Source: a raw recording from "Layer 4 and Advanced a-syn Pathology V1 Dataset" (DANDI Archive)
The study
Alpha-synuclein preformed fibrils, which seed Lewy-like aggregates, were injected into mouse primary visual cortex (V1). Neuronal calcium was then imaged there in vivo, in layer 4 at 3-6 months and in another mouse line at an advanced stage of pathology.

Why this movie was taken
It is one of many recordings collected to follow V1 activity after injection, not chosen for what it shows. Live Scnn1a-Cre:GCaMP8s mouse 1001, 6 months after injection; the file does not say whether it received fibrils or was a control. The run is labelled DG, read as drifting gratings; stimulus times are not stored. GCaMP8s, mainly in layer 4 excitatory neurons, brightens when they fire; it does not label aggregates. Left: two-photon fluorescence. Right: the same field as dF/F above each pixel's 30th percentile in this clip, 0% (black) to +77% (white); fine speckle is noise, embossed edges are tissue motion. Raw frames 653-1252 of 1500 (10 Hz), averaged in fours: 150 frames, 0.4 s apart, 0-59.6 s of the clip. Averaging hides faster events. Frames rigidly aligned and smoothed; bleaching not corrected; contrast fixed. Spatial scale not recorded; orientation may be rotated or mirrored.

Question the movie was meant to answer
Which cells in the field change in calcium signal during the visual stimulation run, when, how strongly, and are any changes shared between cells?

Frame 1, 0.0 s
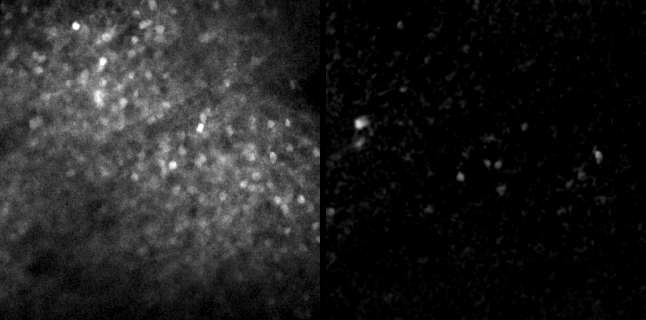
Layer 4 of mouse V1 is the cortex's main entry point for visual signals. Its excitatory cells receive thalamic input, excite one another and are restrained by local inhibitory neurons, then pass activity mainly to layer 2/3. In healthy V1, many of these cells prefer particular grating orientations or directions, so a drifting grating should recruit a subset rather than everyone. When a cell spikes, calcium enters through voltage-gated channels and GCaMP8s brightens; pumps and exchangers then clear the calcium. The study asks whether seeded alpha-synuclein pathology alters this activity, but this mouse's treatment is unknown and aggregates are unlabelled.

Activity is sparse at this moment. Dozens of labelled somata crowd a diagonal band, embedded in diffuse signal probably from neurites and out-of-focus cells, yet few rise above their own baseline. One cell near the left edge is strongly active, with a weaker neighbour beside it; an elongated soma near the opposite edge and a few scattered cells are modestly raised. The brightest resting somata are barely elevated, so their brightness more likely reflects indicator level or resting calcium than current firing. Because the clip starts mid-recording, these signals may be beginning or fading, and without stimulus times they could be visual or spontaneous.

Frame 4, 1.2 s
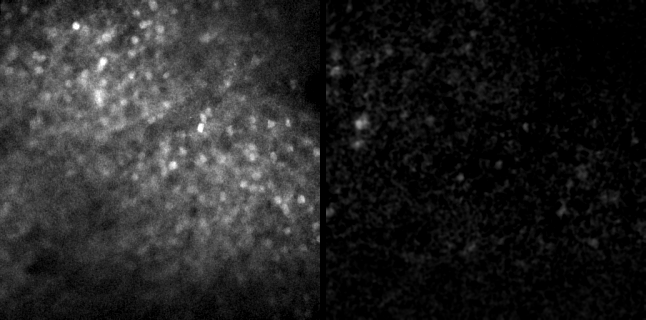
The active cells are mostly quieting, as expected when spiking slows and calcium is cleared faster than it enters. The elongated soma near the edge opposite the strongest cell drops quickly, losing most of its elevation within about 0.4-0.8 s, and its resting image dims too. The small group near the centre fades more gradually and is only faintly raised by 1.2 s. So at least these signals were caught on their way down.

The strongest cell also dims but stays well above baseline, while its neighbour holds roughly steady. GCaMP8s typically decays within a few hundred milliseconds after brief firing, so this persistence probably means continued spiking, although slow clearance of a large calcium load is possible. The differing time courses argue against one abrupt, field-wide shut-off. The faint speckle spread across much of the field at 1.2 s fluctuates between frames and resolves into few cells, so it is not evidence of new shared recruitment.

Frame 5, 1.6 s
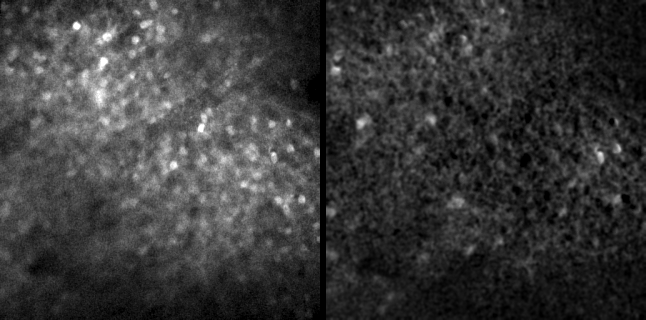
Layer 4's neurites probably take up calcium together here. Within 0.4 s the diffuse signal rises by about 16-21% across the labelled regions, including those with few distinct somata, while cells stay within about half a pixel of their places and keep their contrast. Displacement or defocus therefore cannot explain most of it, although small crescents on several somata near the edge opposite the strongest cell show slight movement. The dark spots lie largely on resting somata that stay near their own baseline while their surroundings rise, so they need not be displaced or inhibited. In layer 2/3 of mouse V1, neuropil activity fluctuates coherently over at least 200 micrometres and depends on brain state (PMC5519560). Shared sensory or arousal input could do the same here, but behaviour is not available.

A few cells stand out above this background. A compact soma a short way inward from the strongest cell brightens without an obvious dark partner, so new spiking is likely, and the elongated soma rises again. The strongest cell stays elevated, whereas its neighbour largely fades into the background, suggesting that they are not simply locked together.

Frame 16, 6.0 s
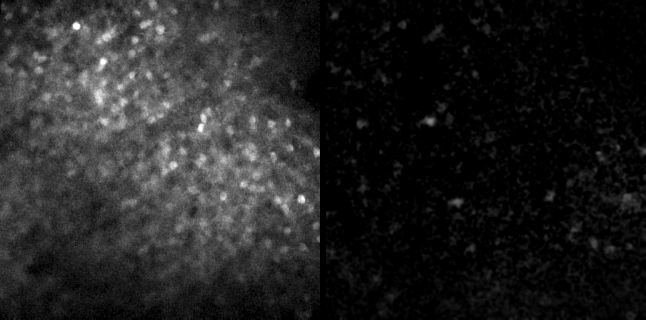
Layer 4 cells are now handing activity from one small set to another rather than rising and falling together. The strongest cell falls by 3.2-3.6 s, recovers briefly at 4.4 s, then drops again by 5.2 s, probably because its spiking comes in bouts and calcium is cleared between them. The compact soma inward of it dips at 2.4 s, recovers by 3.2 s and surges at 3.6 s and again at 4.8-5.2 s, which strengthens the case for real, renewed firing. The elongated soma near the opposite edge stays raised until about 4.4 s. A cell nearer the centre peaks later, around 4.4-5.2 s. The brightest resting soma gives a brief transient around 3.2-4.0 s, so it is bright at rest yet still responsive.

Different tuning or local recurrent input could stagger these cells, but neither can be tested without stimulus times. The diffuse signal waxes and wanes, then drops almost everywhere by 6.0 s. Somata keep their contrast as it falls, so fading neuropil activity explains this better than a change of focus.

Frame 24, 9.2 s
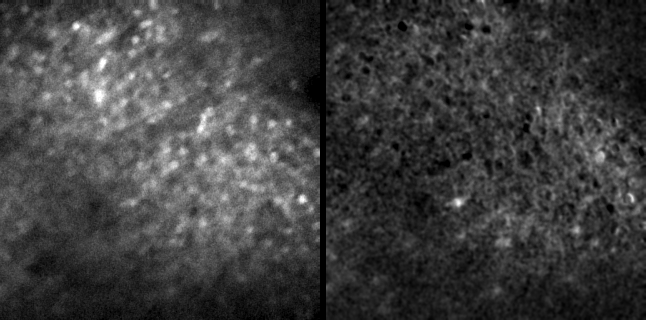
A local pair of cells now carries the clearest activity. The compact soma inward of the formerly strongest cell fades after 6.4 s, while a soma near the field's centre, already slightly raised, strengthens by 7.2 s. An adjacent soma brightens with it and stays high to 8.0 s, then fades by 8.8 s as its partner persists. Shared input or mutual excitation could explain their overlap; their different endings argue against one signal simply spilling into the other. Near the edge opposite the formerly strongest cell, another soma becomes clear at 7.6 s and remains raised to 9.2 s, probably through continued spiking, although its shape changes as the tissue shifts.

At 9.2 s the tissue moves and the image smears diagonally. Diffuse signal rises by about a fifth almost everywhere at once, as at 1.6 s; smearing redistributes light but does not add it, so shared neurite calcium probably contributes most. Many bright resting somata stay close to their own baseline while their surroundings rise and look dark against them, so those spots show neither inhibition nor necessarily displaced cells. Movement-linked arousal could link the two events, but behaviour is not recorded. The central soma's persistence across both stable and moving periods makes it the safer evidence of firing.

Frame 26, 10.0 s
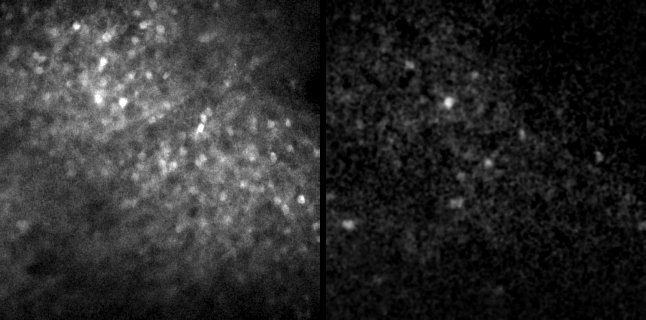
As the tissue settles, layer 4 shows a small, changed set of active cells. At 9.6 s somata regain their contrast while the diffuse signal is still at its height, over a fifth above baseline across the labelled tissue; it then collapses within 0.4 s. Because sharpening comes before the collapse, defocus is unlikely to be the main source. A brief, shared neuropil response fits better, and GCaMP8s can decay this quickly.

A soma between the densely labelled group and the centre begins to stand out at 9.6 s and is the strongest by 10.0 s. It brightens further while the background falls and is compact in both images, so renewed spiking is likely. A soma beyond the band, well away from the formerly strongest cell, also emerges at 9.2-9.6 s and stays raised, while a central soma is clear at 10.0 s. The persistent central soma meanwhile weakens, probably as its firing wanes. Shared drive could recruit these separated cells around the neuropil rise, but the nearby movement and missing stimulus times leave its source untested.

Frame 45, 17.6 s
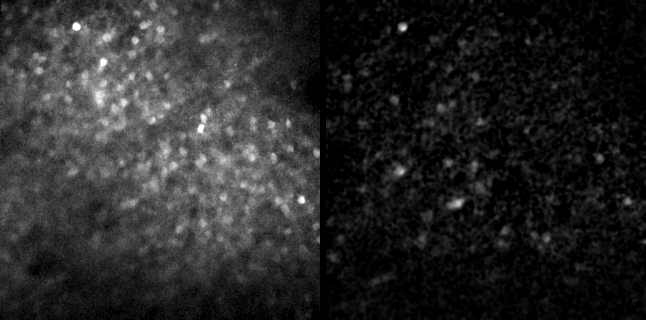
Layer 4 recruits a larger, partly shared ensemble here, then disperses. A soma several cell widths from the previously persistent central cell becomes strong by 10.8 s and stays high to 15.2 s. The elongated edge soma strengthens by 12.0 s, and the cell that led at 0 s returns, peaking near 14.4 s.

By 13.6 s two more separated somata are strong and several central ones are raised, alongside a field-wide diffuse rise. One newly bright cell is obvious in raw fluorescence. Shared sensory or arousal drive, with local excitation, could recruit cells and neurites together; small dark spots are mostly resting somata left near baseline.

The far-end bright soma joins at 14.8-15.2 s and the brightest resting soma of the dense group at 15.6 s, outlasting most of the ensemble as it fades by 16.4 s. At 17.2 s diffuse signal surges again for about 0.4 s, when the persistent central cell and another soma on the left side re-strengthen. By 17.6 s the background is low again, but this central cell stays raised. Recruitment overlaps, yet each cell keeps its own timing.

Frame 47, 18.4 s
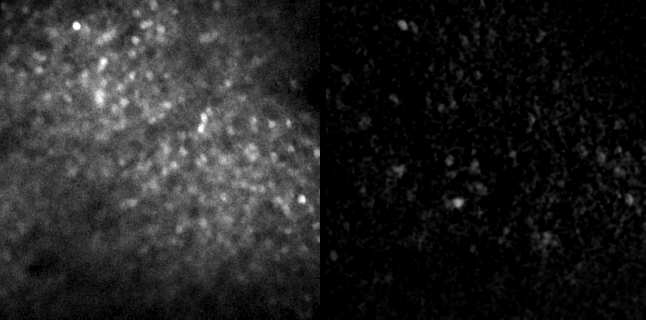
Layer 4 activity contracts further, leaving a soma of the small group just beyond the centre as the clearest active cell. At 17.6 s its signal is elongated, as though an adjoining cell were active too. That flank fades by 18.0 s, while the compact core stays raised to 18.4 s, probably through continued spiking. The soma between this group and the formerly strongest cell's edge loses elevation by 18.0 s and weakens again by 18.4 s, fitting calcium clearance after firing slows. The brightest resting soma of the dense group also falls by almost half, whereas the far-end bright soma stays only faintly raised.

The diffuse signal also falls sharply at 18.0 s while resting somata remain distinct, so reduced shared drive to neurites is plausible. By 18.4 s somata blur slightly and faint signal returns mainly toward the right-hand edge, so a small displacement may contribute there. No new cell clearly joins.

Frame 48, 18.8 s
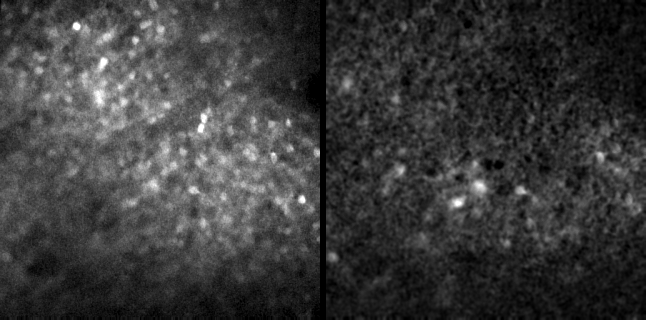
Layer 4 re-recruits a local group within 0.4 s. The core soma just beyond the centre stays strongly raised, probably still spiking, while a close neighbour, only faintly elevated at 18.4 s, becomes nearly as bright in the same place. Another soma farther along the band toward its far end switches on, as does one in the far-end cluster, and both become distinct in raw fluorescence. New spiking is likely in these cells. Shared input or recurrent excitation could link the adjacent pair, but the core cell was already active, so they did not start together.

Diffuse signal rises almost everywhere, yet the far-end bright soma and the brightest resting soma in the dense group lose their elevation, so recruitment is not uniform. Somata are sharper than at 18.4 s, which favours real neuropil drive over a loss of focus. The round dark spots near the active pair coincide with two bright resting somata that stay at their own baseline while their surroundings rise, so they are good evidence neither of inhibition nor of displacement.

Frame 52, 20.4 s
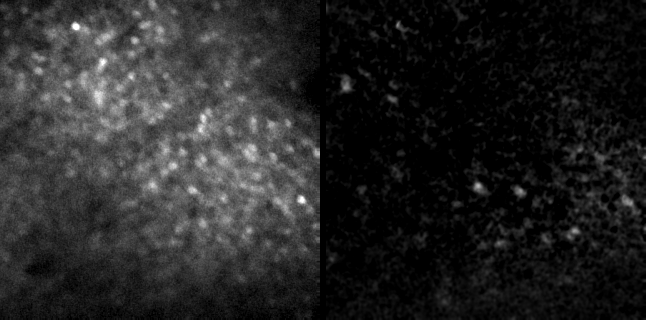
Layer 4 passes through a short, overlapping burst in which activity shifts from the core soma to its close neighbour. The core soma holds until 19.2 s, then fades steadily to near baseline by 20.4 s, while the neighbour climbs to a peak at 19.6 s and is still clearly raised at 20.4 s. The soma farther along the band surges by 19.2 s, stays high to 19.6 s and then weakens. Two somata on the band's flank toward the far end are distinct at 19.6 s, when the far-end cluster cell peaks, and one is still raised at 20.4 s. These staggered rises and falls fit cells spiking at different times under partly shared drive, probably with local excitation; different tuning or local inhibition could also separate the neighbours.

Diffuse signal drops at 20.0 s while somata remain sharp, so waning neurite activity is plausible. It falls further at 20.4 s, when somata blur and a bright resting pair near the band's middle dims, so a focus shift or movement probably exaggerates this final quieting. A dense-group soma near the left edge stays raised from 19.2 s throughout, so the fall is not uniform.

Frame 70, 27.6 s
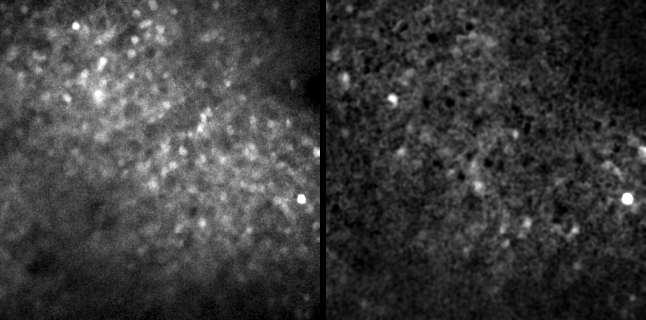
Layer 4 falls to near silence twice, with a different set of cells active in between. The core soma is almost quiet by 20.8 s and the soma farther along the band by 21.6 s, while the core's neighbour lingers, modestly raised, until about 24 s. The brightest resting soma in the dense group strengthens from 22.0 s. At 23.2 s the far-end bright soma, a left-edge soma and an edge soma near the far end switch on beside it. These four separated cells overlap until about 24.0 s with hardly any diffuse signal, so cells can be recruited without a neuropil rise. At 25.2 s only faint remnants persist although somata remain distinct, so reduced spiking explains this lull better than defocus.

From 26.0 s diffuse signal returns across the field and a compact dense-group soma, inward of the left-edge soma, is strong. It stays high at 27.6 s, when the far-end soma is again at the display's ceiling, whereas the brightest resting soma has lost its elevation. Somata keep their contrast, and dark spots are mostly resting cells near baseline, so renewed sensory or arousal drive is more likely than displacement.

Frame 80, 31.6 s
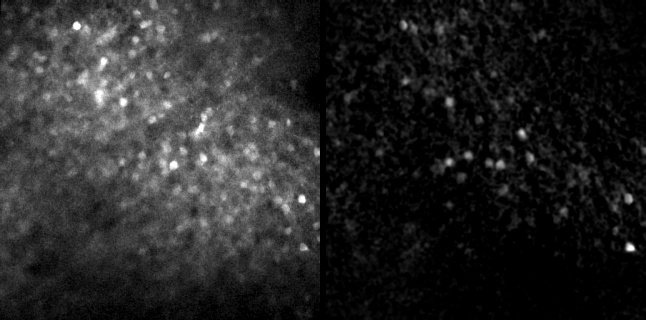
Layer 4 shifts its activity into the central part of the band, where several cells overlap in an ensemble that outlasts the diffuse signal. The compact dense-group soma fades from 27.6 s and is nearly quiet by 29.6 s. Meanwhile a central soma switches on by 28.4 s and stays raised in varying degree throughout. A nearby cell peaks around 29.6-30.4 s and then weakens, and a soma pressed against the bright resting pair in the band's middle joins by 30.4 s while the pair's adjoining bright member hardly changes. A soma between the dense group and centre is raised at 28.4-28.8 s, dips, then returns by 30.4 s. Shared drive with local excitation could make these cells overlap, with individual tuning staggering their onsets.

Diffuse signal peaks at 28.0 s, about a quarter above the field's baseline, rises again to 30.4 s, then collapses by 31.6 s. These somata remain raised and sharp, so their signals are probably genuine spiking rather than background spillover. The far-end soma holds until 30.4 s and then declines, while a different edge soma near it becomes strong by 31.2-31.6 s, so recruitment continues even as the neuropil quiets.

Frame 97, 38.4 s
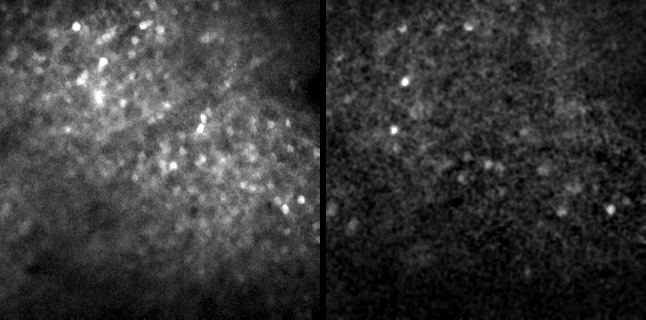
Layer 4 passes through a quiet spell, a modest local ensemble, and then recruits the dense group. At 32.8 s the diffuse signal almost vanishes while somata remain distinct, so weak shared drive is plausible, yet several central cells, including an adjacent pair, stay modestly raised. The edge soma fades by 34.0 s as a soma beside the far-end bright cell becomes strong. At 34.8-35.6 s the far-end cell, the soma against the bright resting pair and several central cells rise with it above a moderate diffuse rise, then mostly weaken; the soma beside the far-end cell remains raised to 38.4 s, probably still firing. A cell near the central pair is strongest at 36.0-36.8 s, then weakens, so these neighbours keep separate timing.

From 38.0 s two dense-group somata are strong: one had been faintly raised at 36.0-37.2 s, while the other appears essentially anew, also in raw fluorescence. New spiking is likely. Diffuse signal rises field-wide while somata keep their contrast, consistent with sensory or arousal drive. The bright resting pair recovers its compact outline as the adjoining soma loses its signal, so its change of shape reflects that cell quieting rather than a plane shift.

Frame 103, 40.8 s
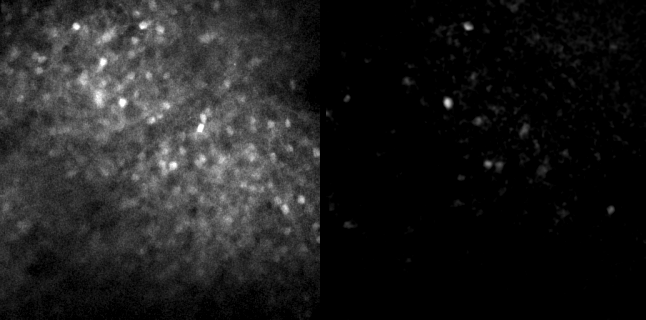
Layer 4's two active dense-group cells quiet, and firing passes to a soma between that group and the centre. The lower dense-group cell fades from 38.8 s, while its partner holds until 39.2 s and then drops, so their calcium, and probably their spiking, ends separately. The new soma is not raised at 40.0 s, switches on by 40.4 s and stays strong, also in raw fluorescence. A weaker cell inward of it rises briefly alongside, so some shared drive is possible.

At 39.2 s diffuse signal surges by about a fifth across the labelled tissue. Resting somata keep their contrast, and most dark spots are somata near baseline within the brighter surroundings, so neuropil activity is a better explanation than displacement. By 39.6 s it is strongest from the centre toward the far end. The adjacent central pair seems to disappear during this episode, but both cells remain above their own baseline; the raised surroundings hide them until the background falls at 40.4 s. By 40.8 s the background has almost vanished while somata remain distinct, so weaker neurite drive is plausible.

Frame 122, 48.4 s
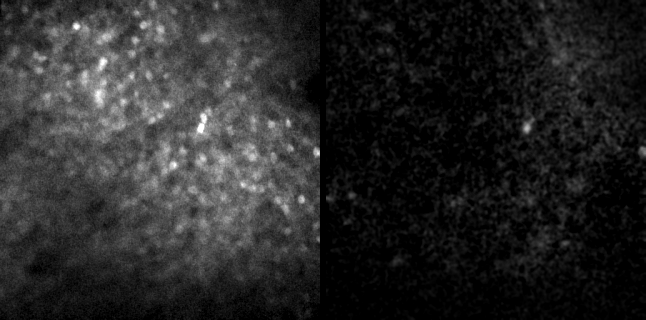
Layer 4 activity narrows from a small central ensemble to one dominant cell. The soma between the dense group and centre fades from 40.8 s and is weak by 43.2 s, probably as its firing slows, but it partly recovers around 45.6 s. The soma beside the far-end bright cell declines by 44.8 s. The adjacent central pair fades together until about 42.8 s, then both members rise again to 44.0-44.4 s; the one that had been weaker now rises more. A central soma near them peaks at 44.4 s as well. Shared local drive with different strength in each cell fits this better than one cell suppressing the other.

One of the bright resting pair, only faintly raised until 44.0 s, climbs by 44.4-44.8 s, stays strong at 46.0-47.2 s and weakens by 48.4 s. Its build-up in two steps and its persistence fit sustained spiking. An edge soma joins at 47.2 s, then dims.

The central ensemble is largely gone by 46.0 s even though diffuse signal returns field-wide, so background neurite drive and somatic recruitment need not rise together. By 48.4 s some somata soften slightly, so displacement may exaggerate the late quieting.

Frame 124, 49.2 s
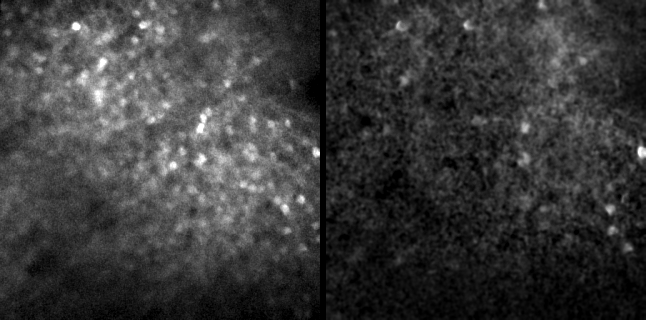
Layer 4 switches from one dominant cell to a broader, partly shared ensemble, mostly within the last 0.4 s. At 48.8 s the active member of the bright resting pair still leads and diffuse signal is only starting to return. By 49.2 s the edge soma surges to become the strongest cell, while three somata at the band's far end and one just beside the resting pair rise together. The far-end three and the resting pair's neighbour also brighten in raw fluorescence as compact spots, so new spiking is likely. The pair member stays raised but no longer dominates.

Diffuse signal climbs across most of the field at the same time, as it did at 13.6 s and 18.8 s. A common sensory or arousal input, amplified by local excitation, would explain cells and neurites rising together. Two dense-group somata, including the brightest resting one, show crescents, and the far-end bright soma is rimmed rather than filled, so displacement contributes and those cells' changes are less certain.

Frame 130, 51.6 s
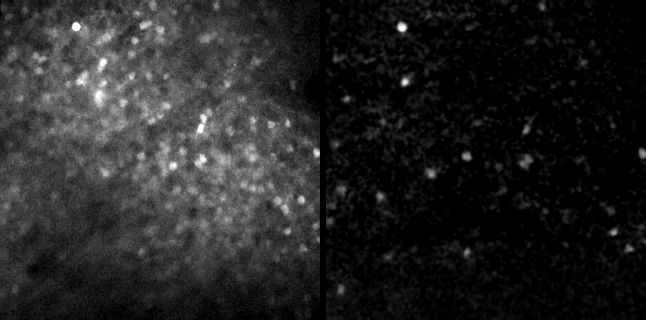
Layer 4 activity becomes a strong, local burst around the neighbour of the bright resting pair, then passes to scattered cells. That soma surges by 49.6 s, when a thin, curved process running from it past the pair also brightens. This is probably one of its dendrites, with calcium entering during spiking or synaptic drive, though a crossing neurite or shift of the pair could contribute. The process fades by 50.4-50.8 s while the soma declines more slowly, fitting faster calcium clearance from a thin neurite.

Diffuse signal is strongest from this soma toward the edge soma until 50.0 s, so shared local input and active arbors are more likely than uniform defocus. Two far-end somata peak alongside and then weaken.

A dense-group soma joins at 49.6 s, and the brightest resting soma, a crescent at 49.2 s, becomes compact and strong by 50.8 s, making real firing more likely. By 51.6 s the diffuse signal has collapsed, yet it and several weaker cells remain raised.

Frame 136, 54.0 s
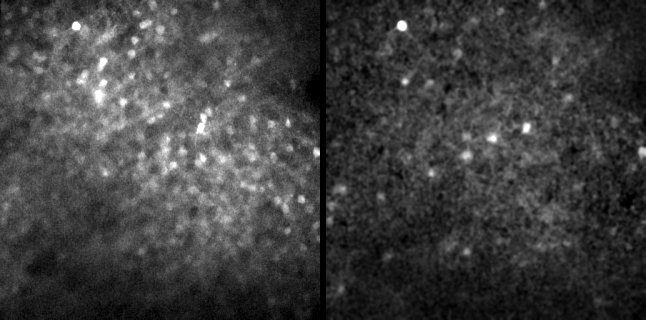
Layer 4 re-engages, with central recruitment beginning before the diffuse rise becomes field-wide. The burst cell beside the bright resting pair keeps fading, probably as calcium clears, while one pair member, only faintly raised until 52.4 s, becomes strong by 52.8 s and stays so. A soma between this pair and the dense group climbs from faint at 52.8 s to strong at 54.0 s. The fast and gradual rises suggest different spike patterns under partly shared drive. The edge soma re-strengthens by 53.2 s, while the brightest resting soma stays high throughout, probably through sustained firing.

Diffuse signal begins around the centre and far end, spreads across the field by 53.2 s and keeps growing to 54.0 s. Somata then hold their places and gain contrast, so spreading neuropil activity is far more likely than tissue shift.

A thin process leads away from the active pair member at 53.2-53.6 s while the burst cell is weak, so the process seen at 49.6 s, which follows much the same path, may belong to the pair rather than to that neighbour.

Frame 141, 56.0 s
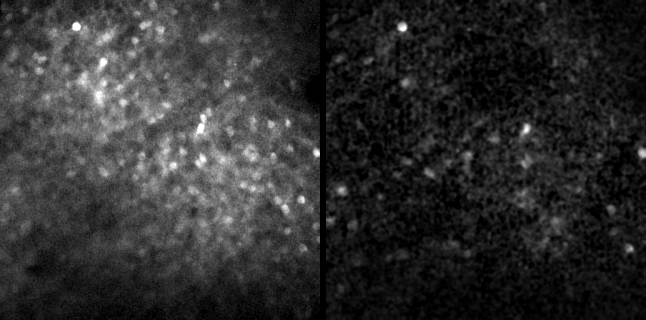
Layer 4's central ensemble breaks up while a few separated cells stay engaged. The diffuse signal peaks at 54.4 s, strongest from the centre toward the far end, just as the active member of the bright resting pair is near its brightest. The soma between this pair and the dense group is already losing its compact peak and is weak by 55.2 s, probably because its spiking has slowed. Dark spots at 54.4 s are mostly resting somata near baseline against the raised neuropil, and the edge soma holds its level, so neither points to displacement.

Recruitment continues as the diffuse signal falls: the edge soma surges by 54.8 s, a dense-group soma peaks at 54.8-55.2 s and then fades, and far-end somata emerge, also in raw fluorescence. By 56.0 s the background has dropped to about a third of its peak while somata remain distinct, so reduced neurite drive is plausible. The brightest resting soma and the pair member stay raised, probably still firing, which argues against a uniform shut-off or simple background spillover.

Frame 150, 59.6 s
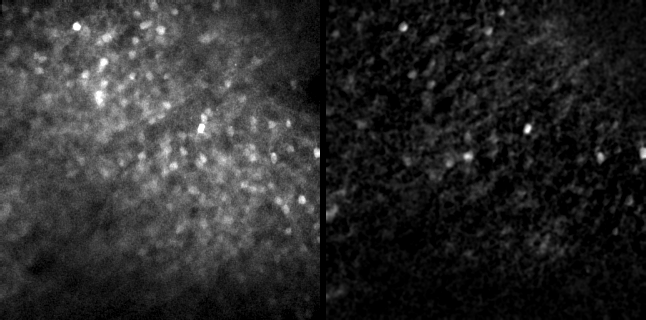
Layer 4 passes through a deep lull, then recruits another small ensemble without returning to uniform activity. By 57.2 s the diffuse signal is almost absent and most somata are near baseline, though still distinct, so weak neurite drive and reduced spiking are plausible. The brightest resting soma stays strong through this lull, then weakens by 58.4 s as others engage and the diffuse signal partly returns.

The active member of the bright resting pair dims to 57.2 s without switching off, then strengthens to 59.2 s. A central soma and the elongated soma between this pair and the edge soma also become strong by 58.0-58.8 s; the latter then fades by 59.6 s while the central cell persists. The edge soma weakens to about 22% above its baseline at 58.8 s and returns by 59.2 s, but embossed texture there suggests displacement, so its dip may not be a firing pause.

Overlapping yet staggered activity again fits partly shared drive with cell-specific timing. Without stimulus times or treatment identity, the clip can link neither to gratings or pathology.

